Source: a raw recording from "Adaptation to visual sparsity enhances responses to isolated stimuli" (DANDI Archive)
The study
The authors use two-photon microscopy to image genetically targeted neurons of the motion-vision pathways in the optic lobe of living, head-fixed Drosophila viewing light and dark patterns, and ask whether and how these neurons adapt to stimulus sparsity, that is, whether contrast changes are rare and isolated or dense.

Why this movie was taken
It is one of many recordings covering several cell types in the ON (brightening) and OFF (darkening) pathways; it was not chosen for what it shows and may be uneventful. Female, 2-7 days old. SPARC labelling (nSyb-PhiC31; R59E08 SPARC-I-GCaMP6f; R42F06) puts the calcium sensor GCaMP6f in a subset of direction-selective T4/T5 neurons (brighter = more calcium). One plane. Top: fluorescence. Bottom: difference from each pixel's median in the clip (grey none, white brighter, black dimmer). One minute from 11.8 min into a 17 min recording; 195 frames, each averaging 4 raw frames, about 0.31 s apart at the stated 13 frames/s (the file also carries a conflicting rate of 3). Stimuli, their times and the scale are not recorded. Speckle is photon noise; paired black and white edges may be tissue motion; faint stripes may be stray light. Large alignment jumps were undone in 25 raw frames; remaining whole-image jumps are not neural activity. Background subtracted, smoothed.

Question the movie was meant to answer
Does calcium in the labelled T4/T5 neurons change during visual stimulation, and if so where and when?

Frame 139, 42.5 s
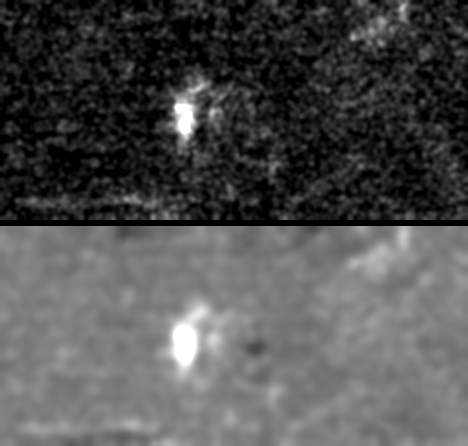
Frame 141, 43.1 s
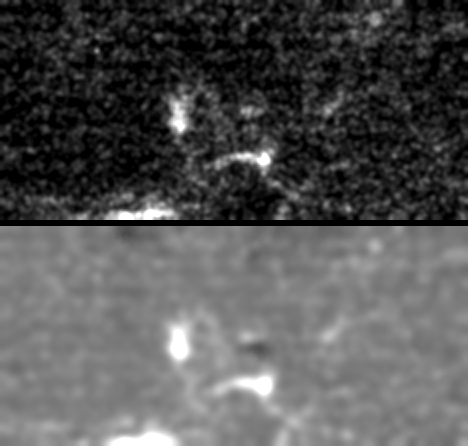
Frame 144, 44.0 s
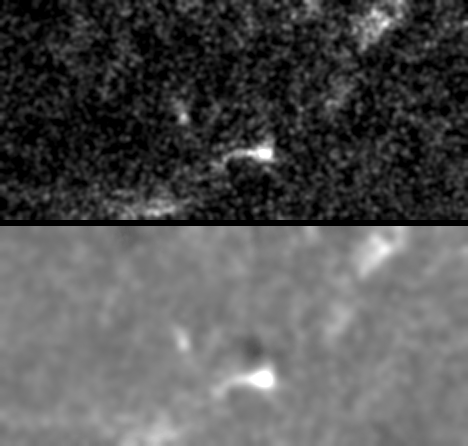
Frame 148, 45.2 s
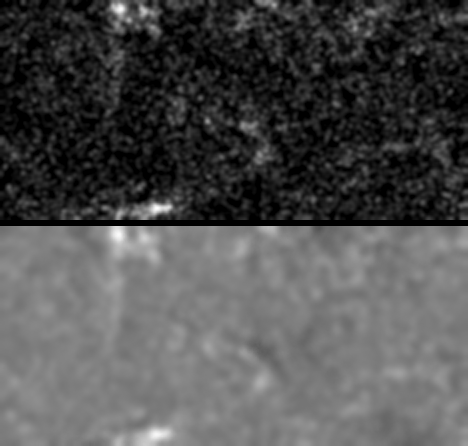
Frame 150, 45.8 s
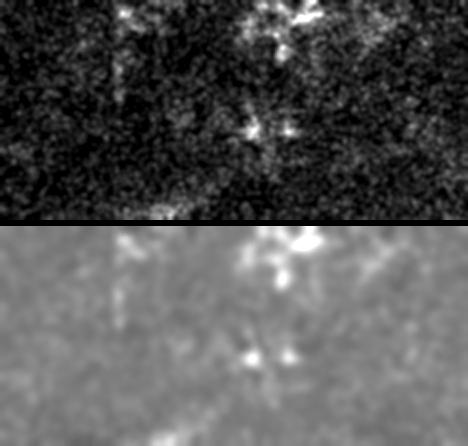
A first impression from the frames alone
Large, brief calcium-like event in a T4/T5 body and then in a neurite with a swelling. Seen: the body goes from near background to the brightest structure in one frame at 42.5 s. The neurite and swelling then peak around 43.4-43.7 s, and both fade nearly in place by about 44.6 s, the thin neurite faster than the swelling. Known: GCaMP6f transients of about a second fit T4/T5 responses, and thin neurites can clear calcium faster than thicker parts. Inference: this is probably a real calcium rise. However, the usual mid-field site is dark throughout, and the lower-edge band moves, so a visit to another depth coincides with the event.

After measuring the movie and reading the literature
Brief T4/T5 calcium-like flash, entangled with tissue movement
Pieces of a fly's motion-detecting neurons light up one after another for about two seconds; in one neurite swelling this is probably an ordinary calcium response, but the tissue was moving at the same moment and the start of the event cannot be separated from that movement.

T4 and T5 cells are the fly's first direction-selective neurons, and brief calcium rises in their fibres and terminals are what this recording was made to catch. What could not be tested comes first: no depth stack, calcium-insensitive channel, stimulus log or raw-rate frames are available, so neither a visual cause nor the plane at onset can be settled.

Seen, once, in one fly: at 42.5 s a compact elongated structure becomes the brightest object within one frame. About 0.6 s later a curved neurite with a swelling peaks, with a streak and the lower band; most has faded by about 45 s. Nothing comparable recurs in this minute.

Much speaks for movement. Lateral jitter is 1.70 px, against 0.28 and 0.20 px in two steadier T4/T5 flies, and the image is least like its median at frames 139-140. The usual site is dark. The body shrinks by more than half and its edge loses 93% of its signal in one frame, too fast for calcium leaving the sensor (established knowledge). Seven of nine peaks in the event are brief, like flicker elsewhere in this movie; with thresholds set from the controls only the swelling counts as slow and smooth.

The swelling is nevertheless hard to explain by movement alone. In frames 143-145 its surroundings match other moments about as well as they match the next frame, yet it reads 314, 319 and 163 where the ten best matches give at most 88, 86 and 79. Its outline holds while it decays. The body passes the same comparison only at the end of its decay (94 and 102 against at most 48 and 72). At onset, frames 139-141, no adequate match exists, so the body's jump remains untested. Steadier T4/T5 movies, two of two, show similar sequences through terminals, neurites and cell-body-like clusters.

I therefore keep a narrow claim: an ordinary calcium response is likely in the neurite swelling (about 80%), less sure in the body (about 60%), with size, shape and order distorted by movement. The first reader's cautious inference stands in part. 'Fades in place' does not hold for the body, and 'the thin neurite clears faster' is not established because the display clips the swelling. Averaging four frames, and the undoing of alignment jumps, may also have shaped the sudden onset.

Whether the compact object is a cell body, dendrite or terminal is unknown. The record's abstract already reports T4/T5 activation, and single-cell T4/T5 calcium responses are published (PMC5582866). Nothing new is left to claim.

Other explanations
Tissue shift alone, partly axial (about 20% for the swelling, 40% for the body). For: lateral jitter 1.70 px median (90th percentile 3.87) against 0.28 and 0.20 px in the two T4/T5 controls; correlation to the median image falls to 0.41-0.45 at frames 139-140; the usual site reads 28-62 in frames 139-145, median 105; body edge lost in one frame; 7 of 9 event peaks brief. Against: matched-frame result at 143-145, shape-stable decay, no return of the structures.
Stimulus-epoch change: stripes occur in 63% of frames to 142 and 2% after, which could be stray stimulus light or an alignment effect. Untestable; compatible with calcium.
Lasting plane change at 43 s: weak; median images before and after correlate 0.91, against 0.95 for two earlier blocks.
Processing: four-frame averaging blurs rapid motion and hides order below 0.31 s; undone alignment jumps (25 raw frames, positions not given) could fall inside the event and make outlines change; smoothing, clipping and the median-difference panel alter shape and decay. None creates a bright object for several frames, but they could produce the apparent single-frame onset and the decay differences. The one-minute excerpt limits the recurrence test.
Noise or repeated frames: excluded.

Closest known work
Nearest: PMC5582866 (opened, passages), calcium responses of single T4 and T5 cells to local flicker and two-step motion. Same cells and signal type; differs in GCaMP6m/GCaMP5, known stimuli and averaging. Nothing is left as new once it and the source abstract are set aside. PMC8371135 (opened, passages): GCaMP6f in inputs to T5, registered for within-plane motion in the passage read. PMC7318612 (opened, passages): axial shifts of a few microns change the brightness of small structures; the rival mechanism, in mouse cortex. PMC5047565 (abstract only): calcium imaging of T4/T5 terminals.

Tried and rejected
Stimulus period from autocorrelation of five sites: no convincing peak. Recurrence by template: best amplitude 0.17 for neurite and 0.14 for body, none convincing; a template of the body's late, shrunken form reaches 0.36 at frame 160 (r 0.64), so a faint resting counterpart may exist. Pale ring near the body in frames 190-193: at most 127 against 217 and r 0.37 at frame 192; identity undecided. First matched-frame test pooled frames 144-145 although they correlate only 0.22 with each other, and my first report misquoted its body range (20-71, not 20-62); replaced by the per-frame test in a check. 'Smooth and slow' as a standalone motion test: too weak, since jitter alone removes it from 45 of 76 degraded control peaks. Faster clearance in the neurite: not established because of clipping.

